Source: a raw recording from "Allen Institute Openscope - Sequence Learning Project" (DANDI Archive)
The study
Head-fixed mice on a running wheel passively watch three 2 s greyscale natural movie clips (A, B, C) while two-photon microscopy images four visual cortical areas at two depths each. Random-order sessions come before and after training sessions with the fixed sequence A-B-C. The study asks whether cortical neurons come to predict a learned sequence, and whether this is common to several areas.

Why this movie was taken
It is one excerpt of many recordings, not chosen for what it shows. It is from a training session, A-B-C repeats 36-46 of 500, 4 min in, with one earlier training session on record. Awake male mouse 703100, 136 days old, Cux2-CreERT2;Camk2a-tTA;Ai93(TITL-GCaMP6f); lateromedial visual cortex (LM), 170 µm deep. GCaMP6f in upper-layer excitatory neurons brightens when a cell fires. Left: fluorescence. Right: same field as dF/F against each pixel's median in this clip, 0% black to +86% white; flickering speckle is noise. 161 frames over 59.58 s (about 0.37 s each, 4 raw frames averaged), so fast events are blurred; 1.15 µm per pixel. Motion-corrected, cropped, shrunk and smoothed. Clips run back to back: C at 0.8 s, A 2.8, B 4.8, and so on. The mouse runs throughout (3 s means 8-21 cm/s). No grey screen is listed.

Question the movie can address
Which cells in this field change in fluorescence, when, and is there any relation to the clips or to running?

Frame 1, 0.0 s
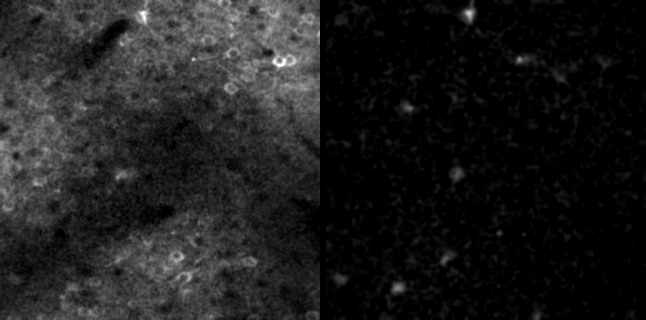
The field is a sheet of layer 2/3 excitatory neurons in LM, a higher visual area that receives strong input from primary visual cortex, along with local recurrent, feedback and running-related modulatory signals. When a neuron spikes, calcium enters through voltage-gated channels, binds GCaMP6f and brightens the cell; the signal then outlasts the spikes by some hundreds of milliseconds as calcium is cleared. Many somata appear as rings because the sensor stays in the cytoplasm and out of the nucleus, while the haze between them is neuropil, the mesh of dendrites and axons. The dark elongated gap beside the brightest upper cell is probably a blood vessel, and the broad dim band across the middle is probably shadow from vessels nearer the surface, so cells there are harder to read.

The experiment asks whether repeated A-B-C makes firing depend on what is expected next. Here clip B is a little over a second in and the mouse is running. Activity is sparse: roughly eight scattered cells or processes stand above their own medians, most strongly the upper soma with its attached process and one low in the field, while most neurons stay near baseline, including several with bright resting rings. One frame cannot show whether these cells are rising or decaying, or whether B or running drives them.

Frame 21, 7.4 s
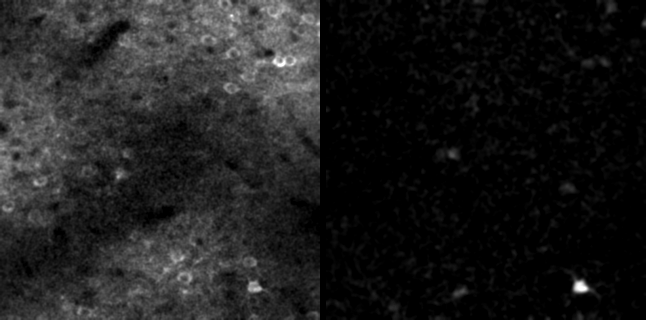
Different small groups of LM neurons fire in turn, each for a second or so, rather than the population rising together. Most cells active at 0.0 s fade within about a second, as expected when brief firing stops and GCaMP6f unbinds calcium. At 1.5 s, 0.7 s into C, a soma in an upper corner and a low soma burst strongly. Late in C (2.6 s) a soma beside the vessel flares, followed at the C-to-A switch by a left-side neuron. About 0.9 s into A (3.7 s) several scattered cells are bright, most strongly one upper ring-shaped soma; a lower neuron fires at A's end and is still dimming at B onset. At 6.3 s, 1.5 s into B, one of the paired bright-ring cells and another at the upper edge light up strongly. The paired cell's dendrites brighten too, probably as backpropagating spikes open calcium channels. It is almost back to baseline now, 0.6 s into C, while the low C cell fires again.

Three of the weak cells of 0.0 s also reappear at 6.0 s, 1.2 s into B both times. Such returns after one 6 s cycle fit cells tuned to particular movie moments. The two strong 6.3 s cells were only faint at this phase one cycle earlier, so response strength probably varies. Continuous running alone does not explain which cell fires.

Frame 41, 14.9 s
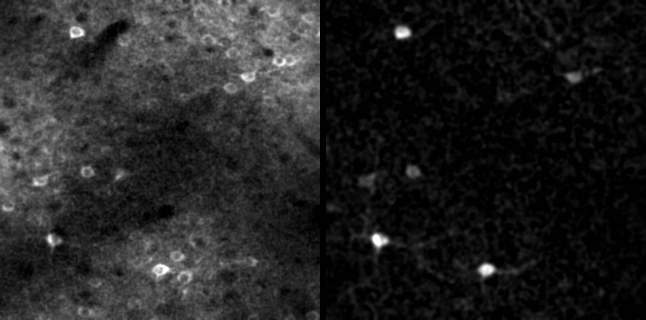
Individual LM neurons now fire again at the same points of the A-B-C cycle, which points to locking to the movie. The paired bright-ring cell that fired 1.5 s into B at 6.3 s does so again at 12.3 s, exactly one 6 s cycle later, its dendrites again filling with calcium signal. The low C cell of 1.5 and 7.4 s is bright again at 13.4 s, 0.6 s into C. Early A recruits two of its earlier cells once more at 9.3-9.7 s. The soma beside the vessel, seen at 2.6 s, flares late in C at 8.6 s and is bright by 14.5 s, 1.7 s into C. Running is unlikely to reproduce that timing. B also draws strong bursts: one upper neuron fills its dendrites at 11.9 s, and another near the ring pair does so at 12.7 s.

The left-side neuron trails the vessel cell by about one frame at 8.9 and 14.9 s, right at the switch, and a cell in the lower ring cluster now joins it. The vessel cell rises before A's images appear, so late C content or anticipation drives it. Visual delay makes late C likelier for the trailing cells too, but with fixed order, sensory tuning and learned prediction cannot be separated here.

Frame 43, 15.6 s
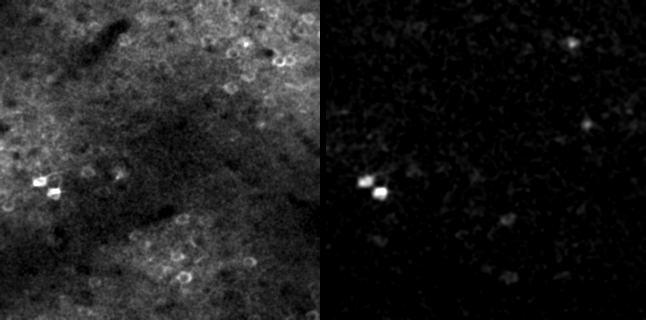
The LM population hands activity from one small group of neurons to another within clip A. The soma beside the vessel is almost back to baseline by 15.3 s, while the two strong lower cells are only partly dimmed and fade by 15.6 s. That is the decay expected once firing stops and GCaMP6f releases its calcium. The vessel cell started a frame or so earlier and also ends first, fitting a response to the end of C, though different calcium loads or clearance could contribute.

At 15.6 s, 0.8 s into A, two adjacent somata flare together within one frame. One was faintly active at 14.9 s but back near baseline in between, so this is a new burst. The other, brighter member had also fired at 3.4-3.7 s and weakly at 9.7 s, both in early A, so the movie probably drives it; the partner's strong firing is new. Shared input or local recurrent excitation could synchronise such neighbours; one coincidence cannot show they are connected. Two cells farther away brighten more weakly, and both were active in early A before. A running-related input would have to repeat at this phase to explain that. The pair's joint return near 21.6 s would favour the movie further.

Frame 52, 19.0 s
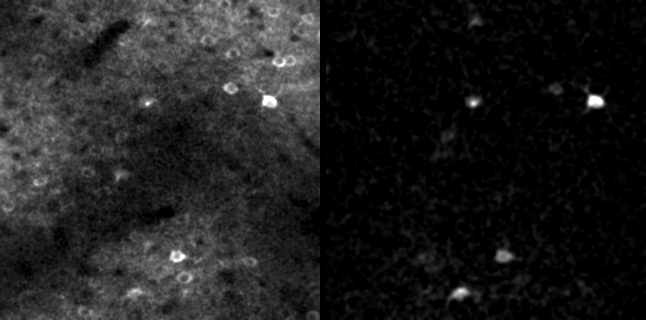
The LM population passes through a near-silent gap and then recruits a different set of cells across clip B. The adjacent pair from 15.6 s is back to baseline by 16.4 s, late in A, when almost no neuron stands out. One upper soma brightens around B onset (16.8 s), and another group of scattered cells 0.3 s later, before activity thins again at 17.9 s.

Late in B, at 18.6 s, two neighbouring neurons fire strongly enough for calcium signal to fill their dendrites, probably through backpropagating spikes; one of them also fired at this phase at 12.7 s. By 19.0 s the other has fallen to a faint residue, so its burst was brief. The repeating cell stays bright while its dendrites dim, suggesting its firing continued longer; thin dendrites typically clear calcium faster. Three further cells now brighten, 0.2 s into C, early enough to reflect late B or C onset. The strongest soma among them, low in the field, was also active in the first 0.3 s of C at 1.1, 7.1 and 13.0 s.

The paired bright-ring cell rises only weakly at 18.2 s, 1.4 s into B, to about a quarter of its earlier responses. Its timing therefore holds while its strength changes between repeats.

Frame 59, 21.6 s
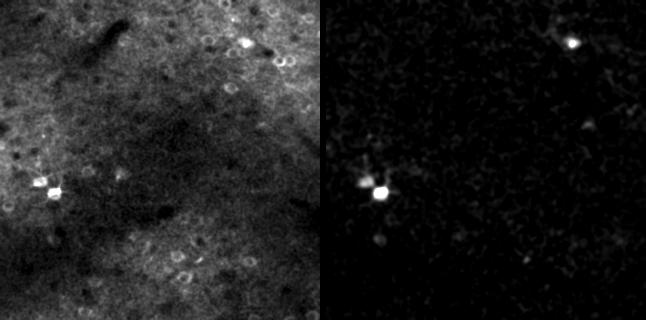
The movie is now the best explanation for the sequence of firing around the C-to-A switch, because the LM neurons replay it one 6 s cycle later. The low C cell fires again at 19.4 s and an upper-edge one follows; as they fade the field is nearly silent at 20.1 s. At 20.5 s, 1.7 s into C, the soma beside the vessel and a neuron in the middle of the field begin to glow. By 20.9 s both are bright together with the left-side trailing neuron. The vessel and trailing cells also fired at 14.9 s, but the middle neuron was weak then and the strong lower-ring cell of that volley stays dark, so membership varies. Calcium signal fills the middle and trailing cells' dendrites, probably through backpropagating spikes. By 21.2 s the vessel cell is back near baseline, while the other two still decay.

At 21.6 s, 0.8 s into A, the adjacent pair of 15.6 s flares within one frame, fulfilling the predicted return. Repeated coactivation makes shared visual tuning or input likelier than coincidence, but does not show a synapse between them. A separate upper soma fires with them, as it did in early A in previous cycles. The volley's first cells start before A, so late C drive or anticipation of A explains them; fixed order cannot separate these.

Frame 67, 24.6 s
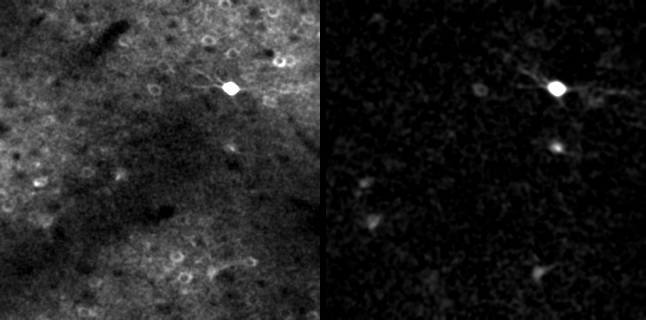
The LM population passes from A's responders through sparse, brief firing into a strong single-cell burst late in B. After 21.6 s the adjacent pair decays unevenly: one soma is nearly at baseline by 22.0 s, while the other keeps a trace until 22.7 s, so it probably fired longer or took up more calcium. A lone lower cell flares at the end of A, as it did in the first two A clips. Then one in the lower ring cluster fires 0.3 s into B, the phase it has kept in every cycle so far, along with one at the upper edge.

At 24.6 s, 1.8 s into B, one neuron goes from rest to intense within a frame and its dendrites fill on both sides, probably through a high-rate burst with backpropagating spikes. It is one of the two dendrite-filling neurons of 18.6 s, the one that faded first then. Its neighbour now barely rises, while the weaker cell below joins it again. The two neighbours therefore share a phase but vary in strength independently.

The paired bright-ring cell brightens only faintly at 24.2 s, its earlier B phase. The movie probably still drives it, with response strength varying across repeats, perhaps through cortical state or adaptation.

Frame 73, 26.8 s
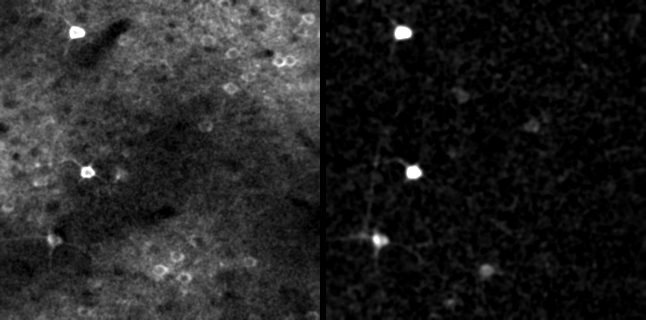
The LM population replays its C-to-A sequence once more, again with firing visibly under way before A. At 26.4 s, 1.6 s into C, the soma beside the vessel and the middle neuron already glow. By 26.8 s, as A begins, both are intense. The trailing neuron, dark at 26.4 s, now shows calcium signal in its soma and several dendrites, and the lower-ring cell that joined at 14.9 s is moderately bright. The vessel and trailing cells have now fired around this switch in all five cycles. Late C content or anticipation of A explains at least the first two cells better than a response to A's first images. The trailing neuron is repeatedly about one frame later, so it may be driven slightly later.

Before that, the late-B burster decayed: its dendrites cleared by 24.9 s, the soma dimmed sharply by 25.3 s and a trace remained at 26.4 s, fitting slow clearance after firing slowed or stopped. C brought back its regular cells in order: one at C onset (24.9 s), the low neuron 0.5-0.9 s in, more weakly than before, and a cell near the upper edge at 25.7-26.1 s, before the volley began.

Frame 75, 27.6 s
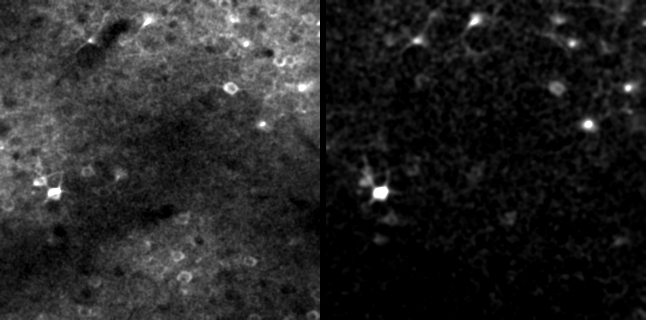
The C-to-A group stops firing early in A, and its calcium is largely cleared over about 0.8 s. By 27.2 s the vessel cell and the middle neuron have each lost more than half their signal, and the trailing neuron has lost its dendritic signal but keeps a brighter soma, fitting its later start. Meanwhile a cell near the right edge flares, and the lower-ring cell brightens a little further.

At 27.6 s, 0.8 s into A, the early-A ensemble returns for a third consecutive cycle. The adjacent pair fires, one soma intense with lit dendrites and its neighbour weaker, and two scattered upper cells that were active at this phase in earlier cycles fire with them. Recurrence at a fixed clip time is strong evidence for real, movie-driven firing. The vessel margin changes shape in this frame and spots appear beside it that were not seen at this phase before, so the tissue probably shifted slightly in depth, perhaps from body movement. The bright-ring pair and other resting rings stay in view at their usual brightness, so the shift is small and only those vessel-side spots remain doubtful.

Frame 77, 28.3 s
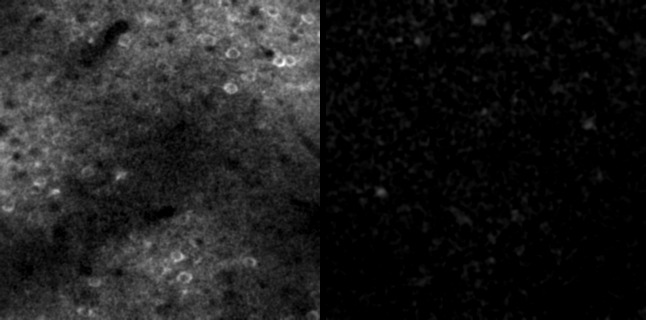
The LM population falls almost silent late in A. The brighter member of the adjacent pair dims stepwise, loses its dendritic signal first and keeps a faint trace at 28.3 s, 1.5 s into A, while its weaker neighbour is already near baseline at 27.9 s. That uneven decay repeats the one after 21.6 s and fits a larger calcium load in the brighter soma. One of the scattered early-A cells on the right also leaves a trace, as expected after real firing.

The vessel outline is still altered at 27.9 s and back to its usual shape by 28.3 s, so the tissue's small depth excursion lasted about two frames, probably a body movement. The bright-ring pair and other resting rings are visible throughout. The vessel-side spot, brighter at 27.9 s and almost gone one frame later, remains ambiguous: firing and depth change could both contribute.

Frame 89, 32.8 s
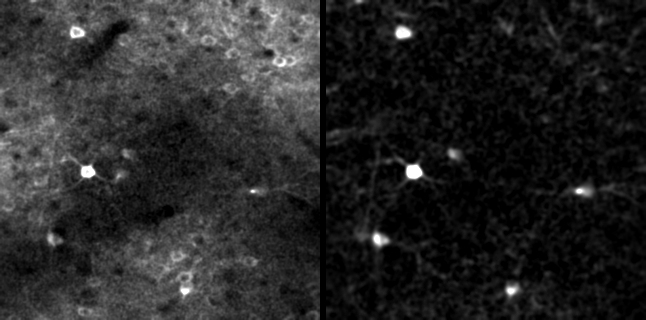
The LM population replays its C-to-A volley yet again, strengthening the case that the movie sets its timing. The vessel-side soma shows no clear rise at 32.0 s, 1.2 s into C, begins weakly at 32.4 s and is bright by 32.8 s, at A onset, together with the middle and trailing neurons. Dendritic calcium is clearest in the middle neuron, probably from backpropagating spikes. Visual delay leaves little time for A's images to act, so late C content or anticipation is likelier; fixed order cannot separate them. Several other cells join, including one toward the right with lit processes, so the volley's extra membership varies.

Before this, recurring cells fired in turn. The lone end-of-A neuron was intense at 28.7 s, and the lower-ring-cluster B cell followed 0.2 s into B. At 29.4 s, 0.6 s into B, the upper neuron that burst at 11.9 s filled its dendrites again, half a second earlier in the clip than before. At 30.5 s the bright-ring cell and the late-B burster rose only weakly, so late-B responses vary more in strength than the volley does. C then brought its onset cell, its low cell from 0.5 s and its upper-edge cell at 32.0 s, all in their usual order.

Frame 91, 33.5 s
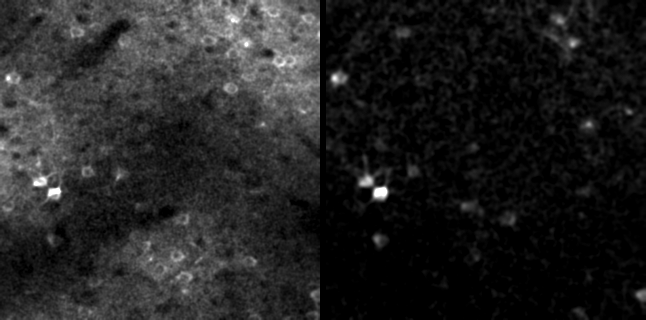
The LM population again hands firing from the C-to-A volley to the adjacent pair, repeating the order of earlier cycles. By 33.1 s the vessel-side soma has lost most of its signal, and the middle neuron has dimmed and lost its dendritic signal. The trailing neuron stays bright until then and falls to about a third at 33.5 s, so it fired later or longer, as in earlier cycles. A low cell and one at the lower right edge flare briefly in between.

At 33.5 s, 0.7 s into A, the two neighbouring somata go from rest to bright within one frame, with calcium signal in their proximal dendrites. Neither stood out at 33.1 s, and this is the fourth consecutive cycle in which both fire; the brighter one has now fired in all six A clips. A's early content is the likeliest driver, amplified perhaps by shared or recurrent input. Most of the fainter upper cells active with them also fired at this phase before, so they belong to the same early-A ensemble. A bright cell at the left edge has no such precedent.

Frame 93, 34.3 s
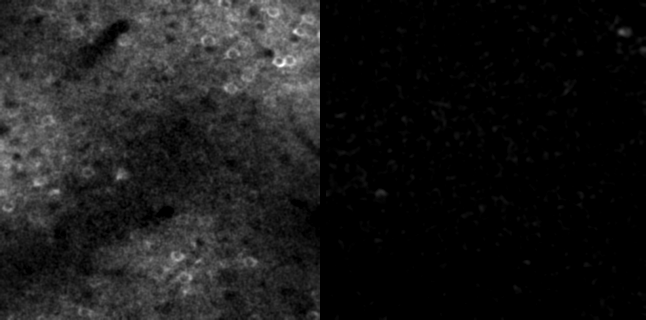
The LM population drops into its late-A lull, with almost no neuron above baseline at 34.3 s, 1.5 s into A. Similar near-silence came at this phase at 16.4 and 28.3 s, so the lull itself seems tied to the movie: these images probably drive few cells in this field, though inhibition could also help. The neuropil between the cells dims as well after the C-to-A volley, so input from surrounding axons and dendrites probably falls too. That also makes the resting rings look fainter.

The adjacent pair stops firing soon after its burst. By 33.9 s both somata have dimmed sharply and their dendrites have cleared, and by 34.3 s only the initially brighter soma keeps a trace, which fits its larger calcium load. A cell near the bright pair flares briefly at 33.9 s, 1.1 s into A, and is already fading.

The other cells seen at 33.5 s fade within one frame, a little faster than the pair. Signals of their size commonly lose about two thirds within a frame here, so brief, weaker firing is enough to explain most of them. The strong cell at the left edge vanishes more completely, so its origin is less certain.

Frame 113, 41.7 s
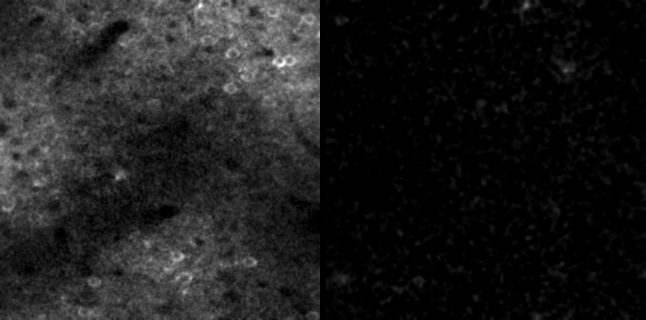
The LM population runs through nearly a full cycle of its recurring ensembles before thinning by 41.7 s, 0.9 s into B. At 35.4 s, 0.6 s into B, the lower-ring-cluster cell brightens at its usual phase, along with a mid-upper soma. At 36.5 s, 1.7 s into B, the late-B burster goes from rest to intense with its dendrites filled, and the bright-ring cell fires with it, its strongest response since 12.3 s. By 36.9 s the burster's neighbour is bright too, with lit dendrites; these are the two cells of 18.6 s. They were only weak at 30.5 s, so late B drives them with variable strength. The burster keeps a faint trace at 38.0 s, fitting a large calcium load, while the low C cell fires strongly.

At 38.7 s, 1.9 s into C, the vessel-side, middle and trailing neurons return together, and at 39.1 s the trailing neuron peaks among scattered A-onset cells. The adjacent pair follows at 39.5 s, 0.7 s into A, its fifth joint return in a row. At 40.6 s, late in A, the lone end-of-A neuron fires almost alone and is nearly at baseline by 41.7 s.

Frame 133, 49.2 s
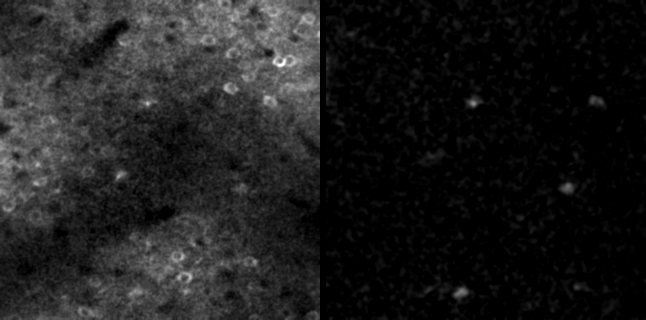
The LM population reuses the same cells at the same points of the cycle. As C begins (42.8 s), one of the two late-B neighbours fills its dendrites while the other brightens only as a ring, the reverse of their strengths at 36.9 s. At 48.8 s both fire again at the end of B; by 49.2 s, 0.4 s into C, the first is decaying, and the low C-onset cell of 42.8 s is bright again.

The C-to-A volley also returns. The vessel-side, middle and trailing neurons rise together at 44.7 s, 1.8 s into C, and the lower-ring cell joins at 45.1 s. At 45.4 s, 0.5 s into A, the brighter member of the adjacent pair fills its dendrites, but its partner rises only weakly, so the two are not obligately coupled. At 46.5 s the lone end-of-A neuron fires with two other somata, so the late-A lull is brief or varies between repeats.

At 48.0 s, 1.1 s into B, an upper neuron beside the quiet bright-ring pair fills its dendrites, as it did at 11.9 s and in weaker form at 42.1 s. The bright-ring cell itself rises moderately at 47.3 s, only 0.4 s into B, and weakly at 48.4 s, so its timing is looser than that of the volley.

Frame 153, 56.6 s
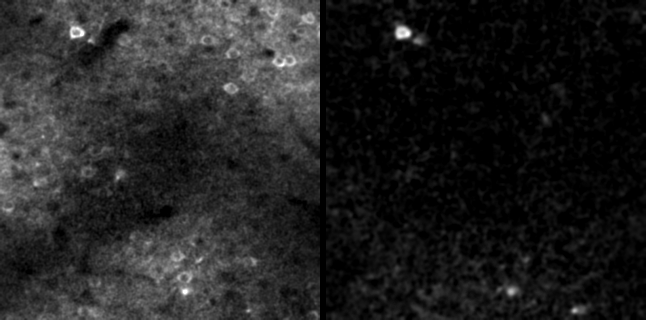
The LM population closes this stretch with its vessel-side neuron firing again just before the C-to-A switch. At 56.6 s, 1.8 s into C, that soma is strong, at the phase of its earlier returns, so late C content or anticipation still explains it better than A. The middle neuron stays near baseline this time. Two weaker low cells that joined around the same switch at 32.8-33.1 s are active again, though a slight change at the vessel margin hints at a small depth shift.

The previous switch brought a fuller volley. Late C was nearly silent at 50.3 s, but at 50.6 s, still in C, the middle neuron was intense with the vessel cell bright, and at 51.0 s the trailing and lower-ring cells followed. From 51.4 s, 0.5 s into A, the brighter member of the adjacent pair filled its proximal dendrites while its partner stayed near baseline. Most of B drew scattered cells, then at 54.7 s, 1.8 s in, the late-B burster became intense and filled its dendrites.

At 55.5 s, 0.6 s into C, an upper-corner neuron fired hardest, with calcium signal along a process, at the phase of its burst at 1.5 s. The low C cell, weak at 49.5 s, was strong again. Both lost most of their signal within about a second.

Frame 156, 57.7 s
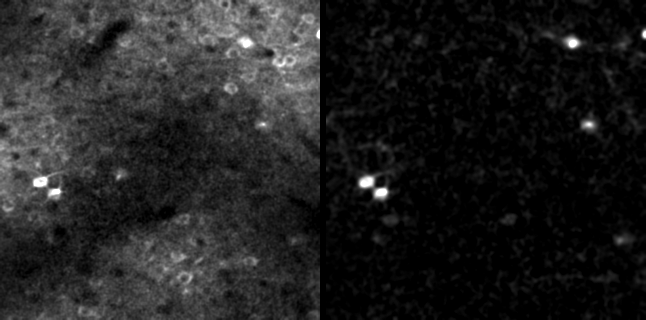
The LM population hands activity from the C-to-A switch to a neighbouring pair in early A. The vessel-side soma still glows at 57.0 s and reaches near baseline by 57.3 s, a decay that fits real firing. The two weaker low cells lose about two thirds of their signal within one frame, much as other brief responses do, so they were probably firing too. At 57.0 s, 0.1 s into A, the trailing neuron flares with calcium along its dendrites, one frame after the vessel cell as usual, and then decays; it has now fired at every C-to-A switch in the clip.

The two adjacent early-A somata then start one after the other: one is bright at 57.3 s, and its resting neighbour becomes intense by 57.7 s, 0.8 s into A, with proximal dendrites lit. They are the pair of 15.6 s, seven cycles earlier, driven by early A content. The neighbour had been weak or silent in the two preceding A clips, so the staggered onset suggests that their shared drive need not be synchronous, or that the first cell helps recruit the second. An upper neuron beside the quiet bright-ring pair also fires, again at its usual early-A phase.

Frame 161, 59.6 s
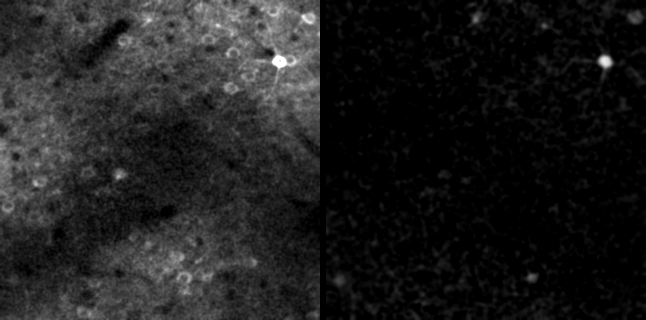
The LM population drops into its late-A lull, then B recruits new cells, ending in a burst from one of the bright-ring pair. The adjacent A cells stop firing soon after 57.7 s: both are faint by 58.1 s and near baseline by 58.5 s, 1.6 s into A, when only a few weak cells remain.

As B begins at 58.8 s, a left-side neuron starts to brighten. It peaks at 59.2 s, when a cell above the vessel also flares, and both have dimmed sharply by 59.6 s.

At 59.6 s, 0.7 s into B, the bright-ring neuron goes from rest to intense within one frame, and calcium signal fills several dendrites, probably through backpropagating spikes. Its neighbour stays at rest, so proximity alone does not make the two fire together. This is the cell that fired strongly 1.5 s into B at 6.3 and 12.3 s and 1.7 s into B at 36.5 s, and more weakly in several other repeats. B probably still drives it, but this onset and its moderate rise 0.4 s into B at 47.3 s show loose timing, perhaps through cortical state or running-related input.

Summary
Layer 2/3 excitatory neurons in LM combine visual, local, feedback and running-related input. Their spikes let in calcium, which GCaMP6f reports with a lag and a slower decay; isolated single spikes are mostly missed under population imaging (PMC8060029). Over 60 s, firing stayed sparse and passed between small groups in an order that repeated every 6 s cycle. C drew a low neuron 0.5-0.9 s in on all ten repeats. A vessel-side neuron flared at the end of every C, and a trailing neuron followed by about one frame at all ten C-to-A switches (3.0 to 57.0 s); a middle neuron joined clearly in seven of them (14.5 to 50.6 s). In early A one neuron fired in all ten clips, and its adjacent partner joined strongly in six (15.6, 21.6, 27.6, 33.5, 39.5, 57.7 s), often before a late-A lull. Late B brought dendrite-filling bursts in two neighbours (12.7, 18.6, 24.6, 36.5, 42.8, 48.8, 54.7 s), with changing strength. One bright-ring neuron fired strongly in B at 6.3, 12.3, 36.5 and 59.6 s and weakly or not visibly otherwise. Most bursts faded within about a second, as expected when firing stops and calcium is cleared.

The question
The movie answers most of it. Of 96 active spots (cells or processes), about 60 repeated clearly when folded at the 6.0 s cycle and none when folded at 5.0, 5.5, 6.5 or 7.0 s, so the movie sets most of the timing. Response strength varies far more than timing. Running can be tested only weakly: the mouse never stops, speed is known only as 3 s means, and activity left after removing the cycle shows no clear relation to it (r = -0.27, 20 bins). In other recordings every visual area, LM included, holds cells tuned both positively and negatively to running (PMC8967903). A small depth shift at 27.6-27.9 s leaves a few vessel-side spots uncertain, but resting rings stay in view. Fixed order means that this movie alone cannot separate sensory tuning from learned prediction.

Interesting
First, the vessel-side and middle neurons rise before A begins (14.5, 20.5, 26.4 s). They could encode late C images or anticipate A. In a random-order clip from the same mouse a week later, the cell matching the trailing neuron fired at the end of all five C clips, whether A, B or C followed, and after no other stimulus. The early-A neuron fired in all nine A clips, whatever came before. That favours tuning to clip content, strongly for the A cell. For late C, a learned prediction triggered by C itself remains possible, and the vessel-side cell could not be matched. Random-order sessions before training, with faster imaging, would test this.

Second, neighbours differ: the early-A pair often fires together but its partner fails in some repeats (51.4 s), and one bright-ring neuron bursts beside a quiet partner (59.6 s). Shared input or connectivity may matter more than proximity. Confidence is moderate, and optical crosstalk needs excluding. Trial-by-trial correlations and paired recording or holographic stimulation could test it.

Third, gain changes from cell to cell. The bright-ring neuron's response ranges from dendrite-filling to weak (18.2, 24.2, 30.5 s). A lower-ring neuron's early-B response falls from about 51% to 12% dF/F across ten repeats, while the trailing neuron stays strong. Adaptation, cortical state or running could act on single cells. The variability is likely real, its cause unknown; regressing all 500 repeats on speed, pupil size and repeat number, with motion controls, would help.

